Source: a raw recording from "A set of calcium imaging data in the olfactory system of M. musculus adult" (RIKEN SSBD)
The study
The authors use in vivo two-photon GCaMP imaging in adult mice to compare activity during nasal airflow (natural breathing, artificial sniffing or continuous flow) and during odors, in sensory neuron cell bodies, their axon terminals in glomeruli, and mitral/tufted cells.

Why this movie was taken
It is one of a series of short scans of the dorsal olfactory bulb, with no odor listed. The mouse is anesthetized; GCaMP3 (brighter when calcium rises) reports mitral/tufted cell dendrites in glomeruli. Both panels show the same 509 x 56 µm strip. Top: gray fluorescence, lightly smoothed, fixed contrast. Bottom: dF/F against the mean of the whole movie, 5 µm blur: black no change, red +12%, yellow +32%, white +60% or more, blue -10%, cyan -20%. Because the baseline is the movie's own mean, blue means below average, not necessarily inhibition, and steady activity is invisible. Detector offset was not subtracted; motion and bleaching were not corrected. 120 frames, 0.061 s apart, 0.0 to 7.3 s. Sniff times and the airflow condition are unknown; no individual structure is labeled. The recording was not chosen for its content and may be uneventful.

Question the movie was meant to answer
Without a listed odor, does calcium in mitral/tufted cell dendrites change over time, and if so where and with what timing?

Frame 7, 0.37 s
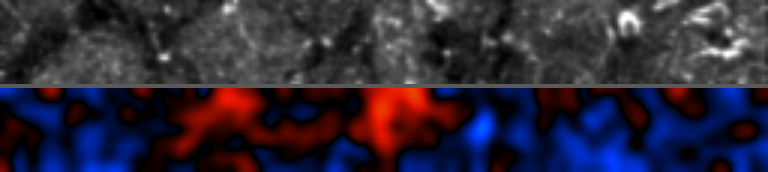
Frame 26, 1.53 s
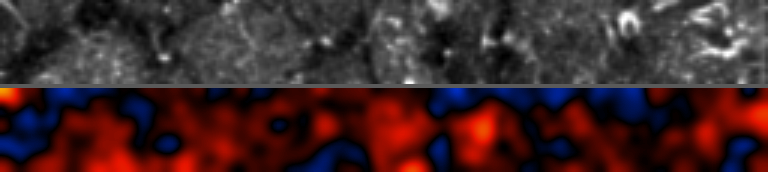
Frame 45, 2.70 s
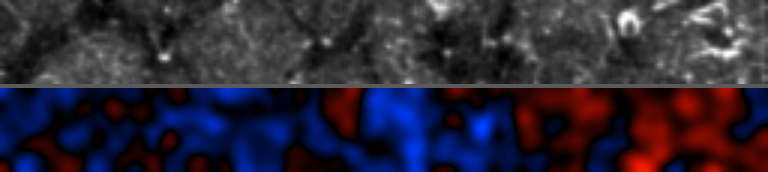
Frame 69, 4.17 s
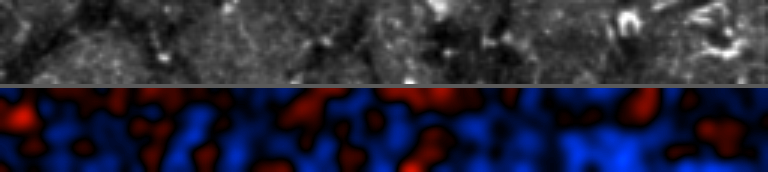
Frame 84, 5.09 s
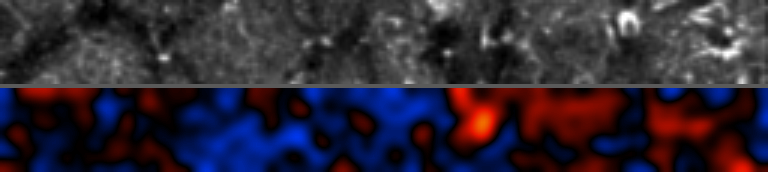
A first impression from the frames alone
Slow, breathing-independent calcium events in one arm of a branched process. Seen: the arm is below its mean during the first shared rises (0.18-0.61 s), reaches about 30% up at 1.53 s, falls to about 20% below by 2.3 s, then climbs from about 16% below at 4.48 s to about 50% up at 5.33 s and is below its mean again by 5.9 s. It stays high at 4.97, 5.21 and 5.58 s while most neuropil is low. The neighbouring arm and bright profiles stay level. Inference: a compartment-restricted calcium event lasting about a second, such as a dendritic plateau or store release, in a cell decoupled from the airflow rhythm, or a separate cell crossing the first. Two events about 3.8 s apart cannot establish an infra-slow rhythm. A local focal shift or movement in a vessel remains possible.

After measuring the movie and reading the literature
One fine bulb process brightens slowly, twice
In one anesthetized mouse recording with no listed odor, a single fine process in the olfactory bulb brightened strongly for about a second in two of two complete events, carrying little of the roughly three-per-second rhythm of the tissue around it; why it did so is untested.

What cannot be tested comes first: there is no structural channel, depth stack, cell tracing, drug or breathing trace. The cause, the cell's identity and whether the two arms are one cell are therefore inference.

What is seen: in this strip the glomerular neuropil follows a shared rhythm near 2.9 Hz, presumably breathing. One fine upright process near x 484 instead brightens slowly, peaking at 1.41 and 5.34 s, in 2 of 2 complete events, with half-widths of 0.86 and 1.17 s. A third rise is cut off. It roughly doubles above its low state on the displayed scale, but an unknown black level may inflate that figure. The slow component far exceeds frame-shuffled noise. Both events share one spatial template (r 0.97), nothing darkens beside it, and registered movement stays within 0.23 um. A shift-plus-gain model still explains 45% of the change, so axial movement of this process alone is unlikely but not excluded.

Three parts of the first reading need narrowing. First, 'one arm': the junction is flat in event 2 but rises 6% in event 1, and a faint line 10 um away rises 15-17% in both events, beyond nearly all of 623 comparison boxes. Second, 'breathing-independent': the arm has no peak near 2.9 Hz, while the same fit finds one in neuropil, but its regression gain is 0.19 +/- 0.10, so weak coupling remains possible. Third, 'decoupled cell': event 1 coincides with three other slow sites in the same movie (r 0.89-0.93); event 2 does not.

Slow local events are common here. Eleven sites away from the edges and complete in time occur across 4 of 4 movies; 6 of 11 show no peak at the rhythm and 5 of 11, all in movie 82, do. The arm is the largest in a check. Its 2 events rise as slowly as they fall, whereas 6 of 8 compared events rise within 0.25 s. That goes against a single burst and requires a ramp in firing or summed bursts.

I favour a spontaneous slow rise in firing of one labelled cell, with a different process crossing it, at about 65%. Shared slow drive, axial shift, a vessel-wall or glial source and a local dendritic plateau each stay below 10%.

The likely source paper was not reachable. The nearest paper I opened reports spontaneous bulb units of which 67% are synchronized to respiration, leaving others that are not. Only the imaged shape in one process is additional, in two events. I score it as a new example of a known kind.

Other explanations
(1) Slow drive shared by several cells rather than one cell's own activity: about 8%. For: event 1 coincides with 3 of 3 other slow sites checked. Against: event 2 with 0 of 3. 
(2) Axial shift of this process alone: about 9%. Test needed: structural channel or stack, not available. For: shift-plus-gain explains 45% of the difference. Against: neighbours 11-16 um away level, same width and position in both events, no flank loss. 
(3) Non-neuronal source (pericyte, vessel wall, glia): about 9%. Test needed: vessel or cell marker, not available. For: two roughly parallel lines beside a dark gap, slow symmetric waveform. Against: indicator stated to be in M/T cells. 
(4) Compartment-restricted dendritic plateau or store release: about 6%. Test needed: proof that the arms are one cell, plus drugs. For: junction flat in event 2. Against: junction +6% in event 1; co-active line 10 um away. 
(5) Noise, saturation or display effects: about 1%.
Remainder: unspecified.

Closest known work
Nearest opened: PMC3166066 (passages). Rat bulb units in vivo: spontaneous activity survives olfactory-nerve block; of units with respiration recorded 67% were synchronized to it. Same: spontaneous activity, not always respiratory. Differs: extracellular spikes. Left as new: only the imaged shape in one process (slow, near-symmetric, about 1 s) in two events. 
PMC6597857 (passages): GCaMP6f, inhalation-linked patterning in clean air, varying prevalence; inhalation-triggered. 
PMC3578271 (passages): ~90% of odor-responsive juxtaglomerular cells fire without odor; no spontaneous neuropil transients except with deep breaths, which differs from the rhythm here. 
PMC6096045 (passages): bursting and plateau-potential juxtaglomerular cells in slices. 
PMC3610170 (passages): M/T GCaMP2, respiration-locked population fluorescence under anesthesia. 
PMC13116878 (passages): ongoing glomerular calcium fluctuations, suppressed by anesthesia.

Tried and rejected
Lateral movement as sole cause: unlikely (registration, flank loss, template), though shift-plus-gain explains 45% and the centroid test is not discriminating. 
Noise: rejected (frame shuffle). Duplicate frames and saturation (0.03%): rejected. 
Propagation: no lag resolved at 61 ms. 
Complete independence from the rhythm: not established (gain 0.19 +/- 0.10); the amplitude test finds none. 
Arm as the only co-active structure: rejected. Scan ghost for the faint line: unlikely, judged by eye from its different profile. 
Claim that slow sites everywhere ignore the rhythm: rejected, 5 of 11 carry it. 
9 of 20 slow sites were set aside as at an edge or cut off in time; among those kept, one in movie 82 has a strong flank loss (-0.52) and may be motion. 
Infra-slow rhythm: untestable with two events.
RAW-DATA HANDLING: enlargement and smoothing spread light over a few display pixels and could make the +6% junction change; the movie-mean baseline makes the blue phases but was not used; the unknown black level could inflate percentages. None makes two one-second events at one site. The record mentions about 28 Hz strips and this file is at 16 Hz; any frame binning is unknown and would hide fast detail only.

